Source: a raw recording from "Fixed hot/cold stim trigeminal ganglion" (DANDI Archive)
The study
The authors image larval zebrafish by two-photon microscopy while flowing water is warmed and cooled in a fixed sequence. They target the trigeminal ganglion, which holds the head's somatosensory neurons; the study description also names the lateral hypothalamus.

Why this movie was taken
It is one of several planes from this fish, each with its own run, in a collection made to survey responses to hot and cold. Nobody chose it for what it shows. The larva is 6 days old, nac -/-; Elavl3-H2B:GCaMP6s; nuclear GCaMP6s brightens as calcium rises. 'vglut' in the file name may mean a second label. Single grey panel, 198 frames, each averaging 5.4 s (brief events are blurred), 0-1073 s; 0.434 µm per pixel, field about 167 µm wide. Neighbouring brain and ganglia may be in view; nothing is labelled. Fixed contrast; no motion or bleaching correction; sideways or depth shifts can mimic activity. Temperature: about 25 °C at start, 20.9 at 91 s, 25.1 at 153 s, 28.5-28.7 at 180-207 s, about 31 at 237-333 s, falling to 20.8 at 436 s and 19.5 at 510 s, 24.3-25.2 at 564-637 s, 30.2-30.8 at 683-745 s, 24.7 at 884 s, 19.6 at 977 s, 27.0 at 1033 s, 27.2 at end.

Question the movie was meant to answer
Does fluorescence of cells in this plane change with water temperature, and if so, where and when?

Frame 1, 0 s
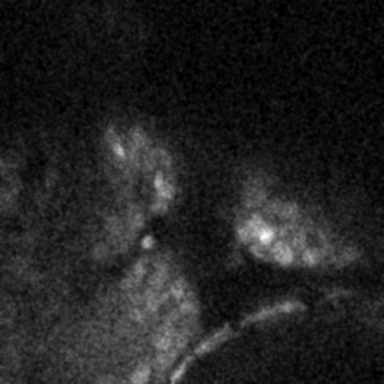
Neurons of the larval head are being watched as they sense water temperature. The compact cluster of rounded nuclei standing apart from the brain is probably the trigeminal ganglion, which lies between eye and ear next to the anterior lateral-line ganglion [PMC10423815], so some of its cells could belong to that neighbour. The broader, dimmer tissue beside it is probably brain, and the thin curved sheet around a dark space may be the otic vesicle wall. These identities are guesses from layout.

From other work, trigeminal neurons cover the head skin with fine endings [PMC10423815] and send a central branch into the hindbrain. Zebrafish TRPV1 opens above about 25 °C [PMC9309644], whereas cooling is less well explained because zebrafish lack TRPM8 [PMC4614861]. Spikes admit calcium, which reaches the nucleus and brightens H2B-GCaMP6s; this reporter decays over about 3.5-4.1 s [PMC8154985], so a single burst can be gone within one or two frames here. Swings between about 19.5 and 31 °C will test whether cells follow heat, cold or the direction of change, and whether they adapt.

At about 25 °C, the putative ganglion is uneven: one small spot outshines everything, several neighbours along the same edge are moderately bright, and the rest are dim. That could mean ongoing activity, but also unequal expression, focal depth or a possible second label. One frame cannot separate these; it sets the baseline before the first cooling.

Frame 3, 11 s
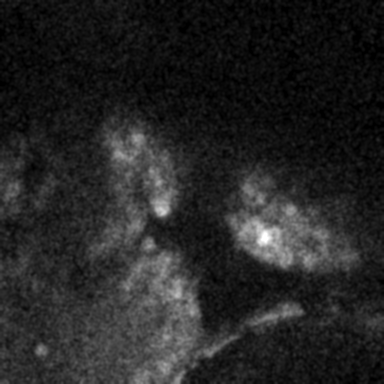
No neuron shows a clear calcium response over these 11 s, with the water probably still near its 25 °C start. Instead, the larva seems to have settled slightly in depth, so the plane now cuts different cells. The probable otic wall, which should not change shape this fast, goes from two segments with a gap to a thinner, nearly continuous sheet. Over the same frames, nuclei sharpen in the front lobe of the putative ganglion, the isolated nucleus beside the brain fades, and a new one appears deeper in the brain. A nucleus at the end of the neighbouring strip also becomes brighter, which could be firing, but a cell entering the plane explains it equally well.

The brightest ganglion spot stays in place and stays bright through this shift, so it was not a brief burst at the start. Tonic firing, high expression or a second label all remain possible. A temperature response will have to stand out from this drift, ideally by recurring in the same nucleus.

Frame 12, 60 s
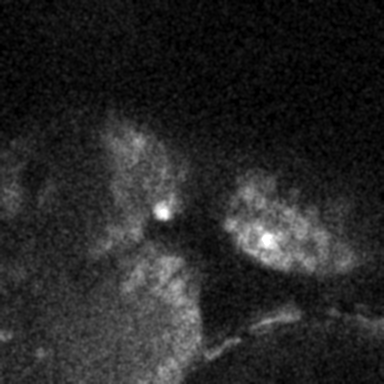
The neurons give no clear, widespread response as the first cooling begins; the water holds near 24.5-24.9 °C until about 41 s, then falls toward 20.9 °C at 91 s. One cell stands out: the nucleus at the end of the strip beside the brain brightens steadily through 27-32 s, then stays at that level to 60 s and now rivals the brightest ganglion spot.

Cold cannot have driven this rise, because it was complete before the water began to fall and did not grow as cooling set in. The cell's arrival in focus is the simpler explanation. The rise began during the earlier settling, and it continues as the small nucleus just behind it disappears, its strip neighbours blur and the probable otic wall breaks into different segments. Firing unrelated to temperature remains possible.

The brightest ganglion cell stays bright, with no clear step that would mark a cold response.

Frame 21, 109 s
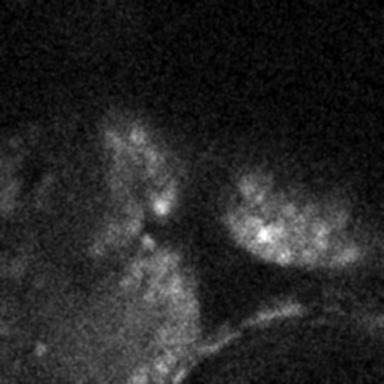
One strip neuron gives the first candidate cold response as the water reaches its first cold point, 20.9 °C at 91 s. A small nucleus a few cells from the strip's end begins to stand out at 82 s, peaks at 93-98 s and is largely gone by 103 s, while the plane of section still looks much the same. That timing fits a calcium rise near the coldest water followed by clearance as rewarming starts, but a single appearance cannot show that temperature drove it.

The putative ganglion neurons show no distinct response. The ganglion's brightest cell and the strip-end cell both stay bright and fairly steady to 98 s, so neither tracks the deepening cold.

By 109 s the larva shifts: the tissue slides by 1-2 µm, the probable otic wall becomes nearly continuous and the ganglion nuclei are rearranged. The shift comes in the seconds after the water turned from cooling to warming, so the temperature change itself may be moving the preparation. The strip-end cell and the brightest ganglion cell dim together here, which the shift explains more simply than loss of cold drive.

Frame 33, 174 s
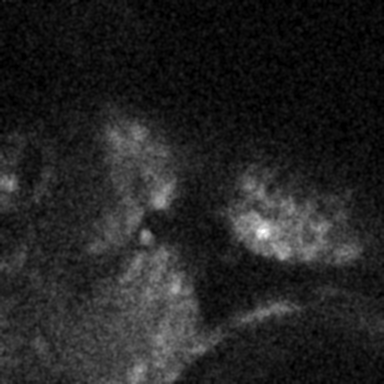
The small isolated neuron between the strip end and the brain gives the clearest change as the cold ends. It appears as the shift brings it into view, is bright at 114 s with the water still near 23.5 °C, and fades by 130-136 s as the water passes 24.5 °C. The plane holds fairly steady over those seconds, so a cold-active neuron falling silent on rewarming fits better than drift out of focus, although its rise is hidden by the shift. It flickers weakly afterwards.

A nucleus at the far medial edge of the probable brain responds in the other direction. It is faint at 153 s, clearly bright by 163-168 s and still bright at 174 s as the water heads from 25.1 °C toward 28.5 °C. Warmth-driven firing fits, perhaps relayed from sensory neurons, but so would a small shift carrying the cell into view.

The strip-end cell drops with the shift near 109-114 s and dims further by 174 s, as the near part of the probable otic wall blurs, so it seems to follow depth rather than cold. The ganglion's brightest cell stays prominent without following the warming, and its neighbours show no distinct shared rise.

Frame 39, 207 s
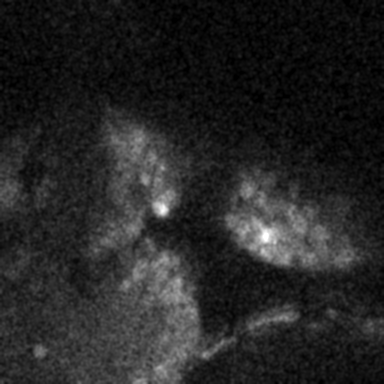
The water is held near 28.6 °C, and the ganglion neurons show no distinct shared response to this sustained warmth. The brightest cell stays bright, and the differences among its neighbours look more like a change of focus than recruitment.

In the strip, a nucleus behind the end cell brightens steadily between about 180 and 207 s. It now exceeds its level in a similar plane during the earlier cold, so warmth-driven firing is possible, though the strip is also coming into sharper focus.

The medial brain nucleus, bright to about 185 s, fades to a diffuse patch by 207 s. A neuron that fires to rising temperature and then adapts could do this. However, the larva drifts in depth over the same seconds. The isolated nucleus beside the brain, briefly brighter at 185 s, disappears, the deep brain nucleus sharpens, and the probable otic wall breaks into segments.

The strip-end cell brightens again with this swap, as it did in the first seconds before any warming. It has been bright in cool, cold and warm water, so its signal probably follows depth. The medial cell remains unresolved: if it responds to warming, it should brighten again during the next rise to 31 °C.

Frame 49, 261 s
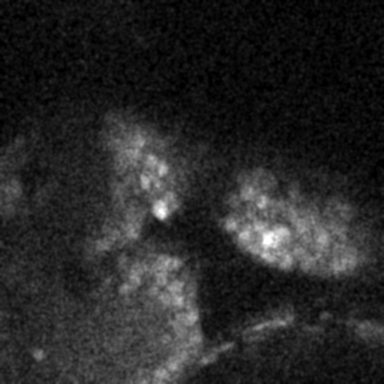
As the water warms from about 28.6 °C to 31 °C, part of the putative ganglion brightens together. At 223 s the cell touching the brightest one on its rear side roughly doubles to match it, and the rear half of the ganglion rises by almost half with it. Most of this is gone by 228-234 s, which the reporter's decay of a few seconds allows. Weaker flares return in the touching cell at 245 and 261 s. The plane also moves slightly at 223-228 s, so depth may add to the first flare, but at 261 s the brain beside it barely changes. Brief heat-evoked firing is therefore plausible; so is firing triggered by movement, since heat drives larvae to swim through TRPV1 [PMC9309644].

Several strip nuclei behind the end cell climb in step with the heat, becoming distinct by 245 s and nearly twice their earlier brightness by 255-261 s. Sustained heat-driven firing fits, with sharper focus probably contributing.

At 234 s the larva clearly shifts: the isolated nucleus reappears while the deep brain nucleus and strip-end cell dim, and all reverse by 245 s. The medial brain cell stays diffuse through this second rise, which weakens its warming response.

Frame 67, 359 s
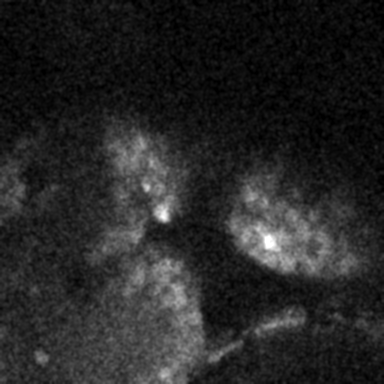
Strip neurons give the most sustained heat-linked signal so far. Several small nuclei behind the end cell stay bright throughout the 31 °C plateau. One dims soon after cooling begins at 333 s, but the more medial one still stands out at 359 s, when the water has only fallen to 28.7 °C. It lies a cell's width away from the 93 s cold candidate and is probably a different, heat-active neuron. Before 337 s the plane is steady, so firing that persists with warmth explains their lasting brightness better than drift.

The putative ganglion flares briefly instead of following the heat. Its rear half rises by about a third at 277 s and less at 332 s, and the cell touching the brightest one flares at 277, 294, 310 and 332 s, falling back between, while the neighbouring brain hardly changes. Short bursts, from heat or from movement, fit better than adaptation or focus.

The medial brain nucleus stands out abruptly at 332-343 s, then fades to a diffuse patch by 359 s. It last brightened during warming, so this return near the onset of cooling weakens a simple warming response. From about 340 s the plane drifts and the probable otic wall changes shape, so the changes at the end of this interval are less certain.

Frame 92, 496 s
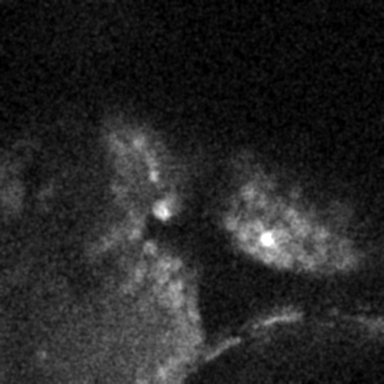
A single neuron gives the clearest cold-linked response so far as the water falls from about 31 °C at 333 s to 20.8 °C at 436 s. The small nucleus between the strip end and the brain is barely visible at 381 s, bright from 392 s as the water passes about 25 °C, and at its peak from 425 to 441 s. It then declines in steps to a dim nucleus at 496 s, although the water remains near 20 °C.

Cold-driven firing fits the rise. The plane is nearly unchanged between 392 and 425 s, and in this same plane the cell had faded by 130 s, in 24.6 °C water. The decline could be adaptation, but the plane drifts away over the same seconds. In a separate run one plane away in this fish (rec_16127443), a nucleus in the same spot stays near its peak to about 511 s, so drift probably explains much of the loss.

In the strip, the medial nucleus that outlasted the heat fades by 375-381 s as the water cools, as a heat-active cell should. A different small nucleus appears weakly near 458 s and clearly at 490-496 s, in the same place as the 93 s cold candidate, so that response has now repeated near a second cold extreme. The ganglion shows no distinct shared response.

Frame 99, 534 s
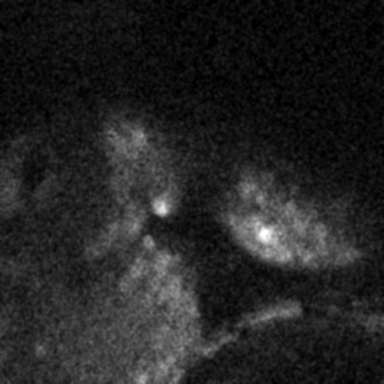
The putative ganglion neurons pass through the coldest water so far, 19.5 °C at 510 s, and into rewarming without a distinct shared response. The brightest cell and the strip-end cell stay bright to 528 s, and both lose some intensity by 534 s.

The nucleus between the strip end and the brain stays modestly visible through the minimum, about twice as bright as on the hot plateau. The plane has moved away from where it was sharpest, so its dimness is weak evidence against steady cold drive; in the neighbouring-plane run, the nucleus in that spot is still near its peak at this stage.

The small strip nucleus, in the same place as the one that brightened at the first cold point, holds to about 501-507 s, weakens at 512 s and is nearly gone by 528 s. A cold-driven neuron falling silent around the turn to rewarming would do this. The strip and front ganglion lobe also rearrange at 512 s, so focus may contribute even though the probable otic wall is steady. By 534 s, soon after the water turned, the larva clearly shifts: that wall thickens and ganglion nuclei blur together. The strip cell must return in the cold near 977 s to count.

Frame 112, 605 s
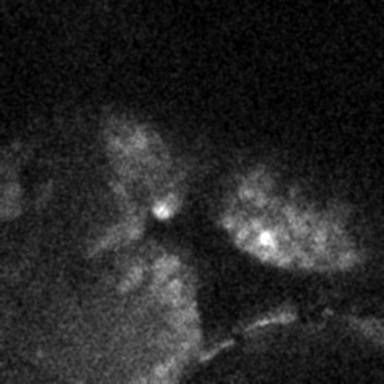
The neuron between the strip end and the brain goes dark as the cold ends, as a cold-active cell should. It is still visible at 539-544 s, flickers to 556 s and is not distinct from about 561-571 s, when the water has returned to 24-25 °C. The shift of 534 s has carried the larva to a plane where this cell was sharp during the 425 s peak, so it disappears from view just where it should be easiest to see. Depth opposition with the strip-end cell does not explain this well, because it is already gone before the plane moves back and the strip-end cell regains brightness by 594-605 s.

The putative ganglion neurons show no distinct shared response as the water settles near 25 °C from 564 s. The brightest cell stays prominent throughout. Many of its neighbours become separate nuclei by 605 s, but the probable otic wall thins from a thick band into fine segments at the same time, so this is probably sharper focus rather than recruitment.

The strip nucleus lost by 528 s does not clearly return, fitting a cold response, and the medial brain cell remains a diffuse patch.

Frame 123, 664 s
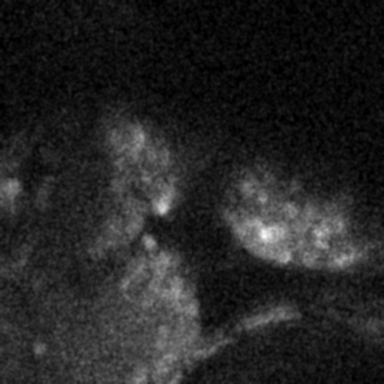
Part of the putative ganglion flares together at 659 s, as the water warms from 25.2 °C at 637 s toward 30 °C at 683 s. The cell touching the brightest one brightens by about half and the rear half of the ganglion by about a third, while the nearby brain and the plane hold steady. The same cells flared at 223 s, also during warming, so a brief heat-evoked or movement-evoked burst is more likely than focus.

Earlier, a small strip nucleus fires in nearly constant 25 °C water: bright from 610 to 621 s, fading at 626 s and not distinct by 643 s. The ganglion and probable otic wall hold fairly steady meanwhile, so a burst of at least 10 s followed by calcium clearance is plausible, and it is probably spontaneous. A different nucleus nearby stands out at 654 s but is lost by 664 s.

Between 659 and 664 s the larva shifts abruptly. The wall thickens, the deep brain nucleus appears, and the brightest ganglion and strip-end cells dim. The nucleus between strip and brain reappears at about half its cold peak, so it is not completely dark in warm water. The medial brain cell brightens as a warming cell should, but with this shift.

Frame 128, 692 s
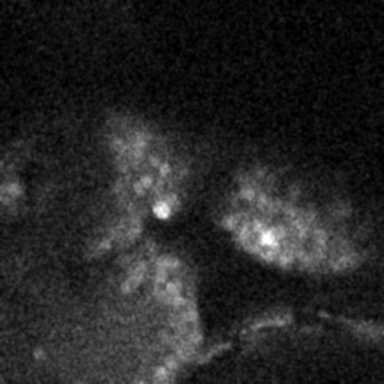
Strip neurons light up again as the water reaches the second warm plateau, 30.2-30.8 °C from 683 s. Several small nuclei behind the end cell gain brightness from about 675 s and are clear by 692 s, in the same places as those that glowed through the first hot plateau. The strip-end cell brightens and tightens with them while the probable otic wall breaks into segments, so sharper focus contributes. However, the larva lay in nearly this plane at 605-650 s in 25 °C water, with the strip-end cell bright, and those nuclei were then dim. Repeated heat-driven firing is therefore the better explanation.

The putative ganglion shows no distinct shared response after its flare at 659 s, and its brightest cell stays bright.

The nucleus between strip and brain fades unevenly after 675 s and is lost soon after 692 s, as the strip-end cell gains. Heat and the changing plane could both remove it. The medial brain cell flickers, strongest at 686 s, but does not build with the heat, weakening a sustained warming response.

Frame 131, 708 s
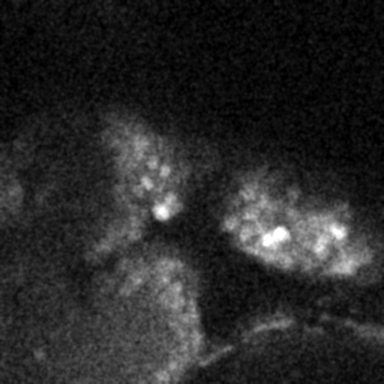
Several putative ganglion neurons brighten together in the strongest shared response so far. The cell touching the brightest one is inconspicuous at 703 s but matches or exceeds it at 708 s. At the same time a rear cell becomes very bright, others nearby and along the rear edge brighten less, and the rear half as a whole doubles its signal. The brain does not change and the probable otic wall looks much as before, so focus is a poor explanation, and near-simultaneous calcium entry is more likely.

The same touching cell and rear group flared more weakly at 223, 277 and 659 s. All of those came in warm or warming water, so this is a recurring ensemble rather than a single event. It does not follow the temperature itself: the water has been at 30.2-30.8 °C since 683 s. Heat-sensitive endings firing in bursts would fit, but so would a movement or touch that recruits many sensory neurons at once, because heat also drives larvae to swim through TRPV1 [PMC9309644]. No tail or muscle is in view to separate these.

The strip nuclei stay bright, as on the first hot plateau.

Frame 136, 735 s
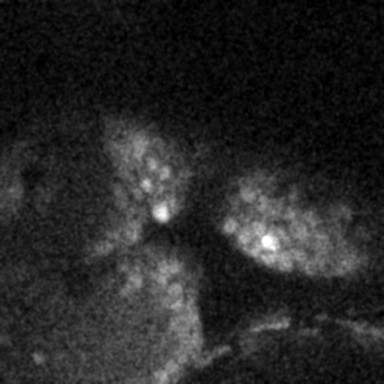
The neurons that brightened together at 708 s do not sustain their response, although the water stays at 30.2-30.8 °C throughout. The rear cell keeps about a third of its rise at 714 s, while the cell touching the brightest one is back near its resting level. Losses of this size fit calcium clearance from one burst, given a reporter decay of about 3.5-4.1 s [PMC8154985], with the touching cell perhaps finishing earlier.

At 724-730 s the same group brightens a second time, at about half or less of the first rise, and is no longer distinct by 735 s. Calcium was already near rest at 719 s, so this is probably a second, weaker burst and not the tail of the first. Small depth wobbles, seen as changing dots along the probable otic wall, may add to the flicker, but the brain's signal and the overall plane hardly change.

Repeated bursts in a steady hot bath rule out simple heat-following firing in this group. Heat-triggered bursts and movement-triggered firing both remain open. The strip nuclei behave differently: they stay bright without interruption, as a sustained heat response would.

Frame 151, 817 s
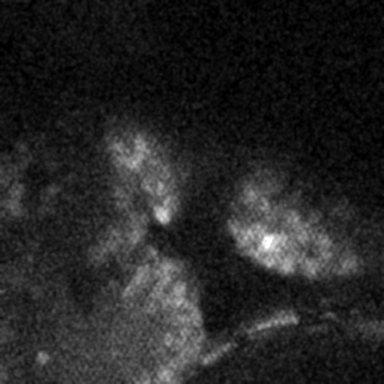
The heat-active strip neurons lose their signal as the water cools after 745 s. Several small nuclei behind the end cell stay clear to 763 s. The more lateral one falls sharply between 760 and 811 s, while the medial one is brightest at 773 s and only weakens slowly, still partly raised at 817 s. The same order followed the first plateau: lateral first, medial later. Firing that stops at different temperatures would look like this. The plane also drifts from about 770 s, and the brain's nuclei are rearranged by 817 s, so some of the loss is probably focus.

In the putative ganglion, the cell touching the brightest one keeps flaring briefly, at 757, 778 and 789-795 s, more weakly than at 708 s, and is lost by 800 s. Some rear cells brighten with it at 795 s. The water is falling by then but is still near 28.5 °C, so these flares do not require rising temperature; they fit intermittent firing in warm water, from heat or movement, though drift at 795 s adds doubt.

The nucleus between strip and brain has not repeated its 425 s rise, with the water still near 27 °C.

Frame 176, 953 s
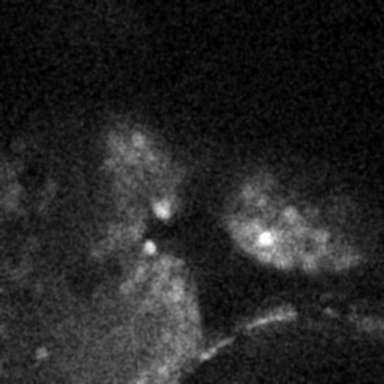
The small neuron between the strip end and the brain repeats its cooling response. It is only faint at 839 s, near its dark level at 861-882 s and barely visible at 910 s, then bright from 920-931 s and brighter by 942-953 s, as the water falls from 24.7 °C at 884 s toward 19.6 °C at 977 s. The strip-end cell stays bright and the probable otic wall looks similar through 931 s, so drift alone does not explain the rise.

Calcium entry driven by cold, whether from the cell's own sensitivity or relayed input, now fits well. As in the earlier cooling, the rise comes when the water drops below about 22-25 °C, and the cell was dark in warm water. Its weak showing before 91 s is probably a matter of depth: it was poorly in view then and bright at 114 s once a shift exposed it. In a separate run one plane away in this fish (rec_16127443), a nucleus in the same spot brightens in all three coolings.

In the strip, the medial heat-active nucleus declines gradually to its dark level by about 930 s, as the bath leaves the mid-20s. One strip nucleus stands out at 931 s but has gone by 953 s, when the wall changes, so focus probably contributes there. The ganglion shows no distinct shared response.

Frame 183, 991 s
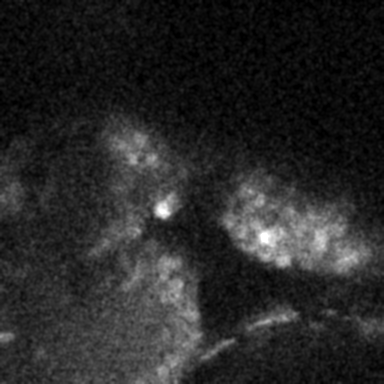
The putative ganglion brightens broadly at 985-991 s, just as rewarming begins from 19.6 °C at 977 s. Its rear half doubles its signal and the cell touching the brightest one brightens modestly. These are largely the same cells that fired together at 708 s, and the brain's overall signal does not change, so a shared burst is more likely than focus. The water is still near 20 °C, so heat cannot be the trigger; the turn to warming, a movement or a touch could be. Two strip nuclei and a new structure at the medial edge appear at 991 s, and the plane moves slightly, so depth may contribute.

The small neuron between the strip end and the brain loses its signal over the same period. It drops after 958 s, is faint by 980-985 s and lost by 991 s, although the water falls until about 977 s. Adaptation could do this. However, the plane is drifting away, and a nucleus deep in the brain fades alongside it. In the neighbouring-plane run, the nucleus in that spot stays near its peak to the end of the cold, so drift is the likelier cause.

The strip nucleus that appeared near the first two cold points is absent at 970-980 s, so its cold response repeats twice but not a third time.

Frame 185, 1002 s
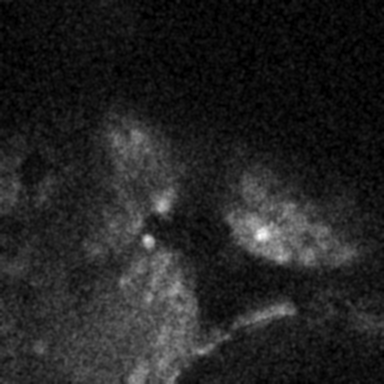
The ganglion's shared brightening ends and the larva then shifts in depth as the water rewarms. The rear half has lost most of its extra signal by 997 s, while the plane is still much the same; that speed fits clearance from a burst, given the reporter's decay of about 3.5-4.1 s [PMC8154985]. By 1002 s the shift takes over: the ganglion's outline shrinks as rear and upper-edge cells leave view, and the probable otic wall thickens until its segments nearly join. Shifts like this have repeatedly come soon after the water turned to warming, so temperature change probably moves the preparation.

The small neuron between strip and brain returns, faint at 997 s and sharp and bright at 1002 s, as the strip-end cell dims. The shift explains why it comes back into view. Its brightness is still consistent with cold-driven firing, because the water has only reached about 22 °C. If cold drives it, it should fade within seconds as the bath passes about 24 °C.

The brightest ganglion cell stays prominent but softens, without a distinct temperature response.

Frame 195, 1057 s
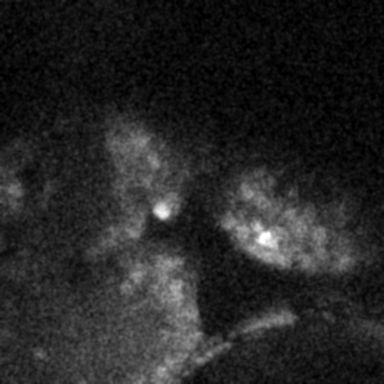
The small neuron between strip and brain switches off as the water rewarms. Still bright at 1007 s, it is nearly gone by 1013 s, when the water has reached 24.5 °C, and does not return. The larva remains in the plane that showed the cell clearly at 1002 s, so loss of focus is a poor explanation, and the drop fits nuclear calcium clearing over a few seconds. This is the third time it has faded at about 24 °C on rewarming, after 114-136 s and 540-571 s, supporting a cold response.

The medial brain neuron changes in the opposite sense as the water climbs to 27.0 °C at 1033 s. Its diffuse patch resolves into a distinct nucleus by 1029 s and stays visible to 1062 s. It also brightened while water warmed at 163 and 664 s, so a warming response is possible, but its weak showing during the climb to 31 °C near 240 s and its return near cooling at 343 s argue against a simple one.

The putative ganglion shows no distinct shared response through rewarming. By 1057 s its brightest cell, a neighbour on its front side and many others stand out together, but the tissue has shifted and the strip-end cell sharpens too, while the water is almost steady near 26.5 °C. Refocusing is therefore likelier than heat-driven recruitment.

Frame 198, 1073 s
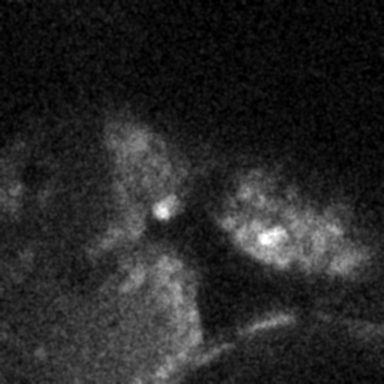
The ganglion's shared flare returns at the very end, as the water warms slightly from 26.4 to 27.2 °C. The cell touching the brightest one on its rear side is inconspicuous through 1068 s, then nearly matches it at 1073 s, and rear nuclei stand out with it. They occupy the same places as the group at 708 s, so this is probably the same ensemble, here about 4 °C cooler. The ganglion's rear outline extends and the probable otic wall thins a little, so depth may contribute, but the brain hardly changes. Movement, a response to warming or spontaneous shared firing could each produce it; steady heat is not needed.

The medial brain nucleus fades from 1068 s despite nearly constant warmth; adaptation or drift could explain it.

Across both cycles, two kinds of cell follow temperature in a way depth does not fully explain. Strip nuclei are bright on both hot plateaus, and the neuron between strip and brain is bright in the cold and dark in the warm. The ganglion group instead flares briefly, only in warm or warming water. Motion-corrected recordings that follow each nucleus in depth would be needed to confirm all three.

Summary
Water temperature should reach these neurons through skin endings and their relays. From other work, zebrafish TRPV1 opens above about 25 °C [PMC9309644], zebrafish lack the cold channel TRPM8 [PMC4614861], and nuclear GCaMP6s decays over about 3.5-4.1 s [PMC8154985]. The cluster is probably trigeminal ganglion and the adjoining tissue probably brain; both identities rest on layout.

Through two full cycles between about 19.5 and 31 °C, three kinds of signal stand out. Small strip nuclei glow throughout both hot plateaus and fade on cooling. The neuron between strip and brain is bright in cold water and switches off near 24 °C on rewarming. Part of the putative ganglion, chiefly a cell touching the brightest one and a rear group, flares for seconds at a time, most strongly at 708 s.

The preparation also moves with the stimulus. The tissue slides by up to about 3 µm and changes depth, lagging the rate of temperature change by about 11 s, in this run and in two other planes of this fish. Drift is therefore not independent of temperature and can imitate a thermal response.

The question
Yes for some cells, with moderate confidence. In the strip, two nuclei at the same sites are about twice as bright at 255-330 s and 700-760 s (30-31 °C) as at 590-655 s, when the plane was similar, the strip-end cell was bright and the water was near 25 °C. Between strip and brain, one nucleus peaks at 425-441 s and 942-958 s; in the same planes in warm water it is mostly dim, apart from brief partial returns at 185, 234 and 669 s. Its reappearance at 1002 s came in water still near 22 °C. In a run one plane away, a nucleus in the same spot brightened in all three coolings, including the first, which this plane largely missed.

The putative ganglion answers less clearly. Its shared flares, including 223, 277, 659, 708, 724, 991 and 1073 s, all fall in warm or warming water, with none between about 340 and 980 s in cold or deep cooling. They are brief, one came at 20 °C just as rewarming began, and none tracks temperature, so movement is a real alternative. The medial brain cell brightened at 163, 664 and 1029 s during warming but also at 332-343 s near cooling onset. Weak responses could still be hidden by drift.

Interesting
1. The same ganglion ensemble flares repeatedly in warm or warming water. Heat could fire its skin endings in bursts, or heat could make the larva swim and movement recruit them. Confidence that the group recurs is moderate to high; confidence in its cause is low. Record tail movement with fast volumetric imaging and a calcium-insensitive nuclear marker, then repeat after paralysis: if flares persist without movement, heat itself is the likelier trigger.

2. A single neuron outside the brain mass appears active in cold water although zebrafish lack TRPM8. Its cold response has moderate confidence because a second plane agrees; whether it senses cold directly is unknown. Follow it in depth, trace its processes, and test whether it still responds when synaptic transmission is blocked.

3. Another small strip nucleus, next to the heat-active cells, appears near the first two cold points (93 and 490-501 s) but not the third. Heat- and cold-active neurons may lie within a cell's width of each other, with low to moderate confidence. Image this strip in a stack through several cycles: a real cold cell should return each time at the same position.

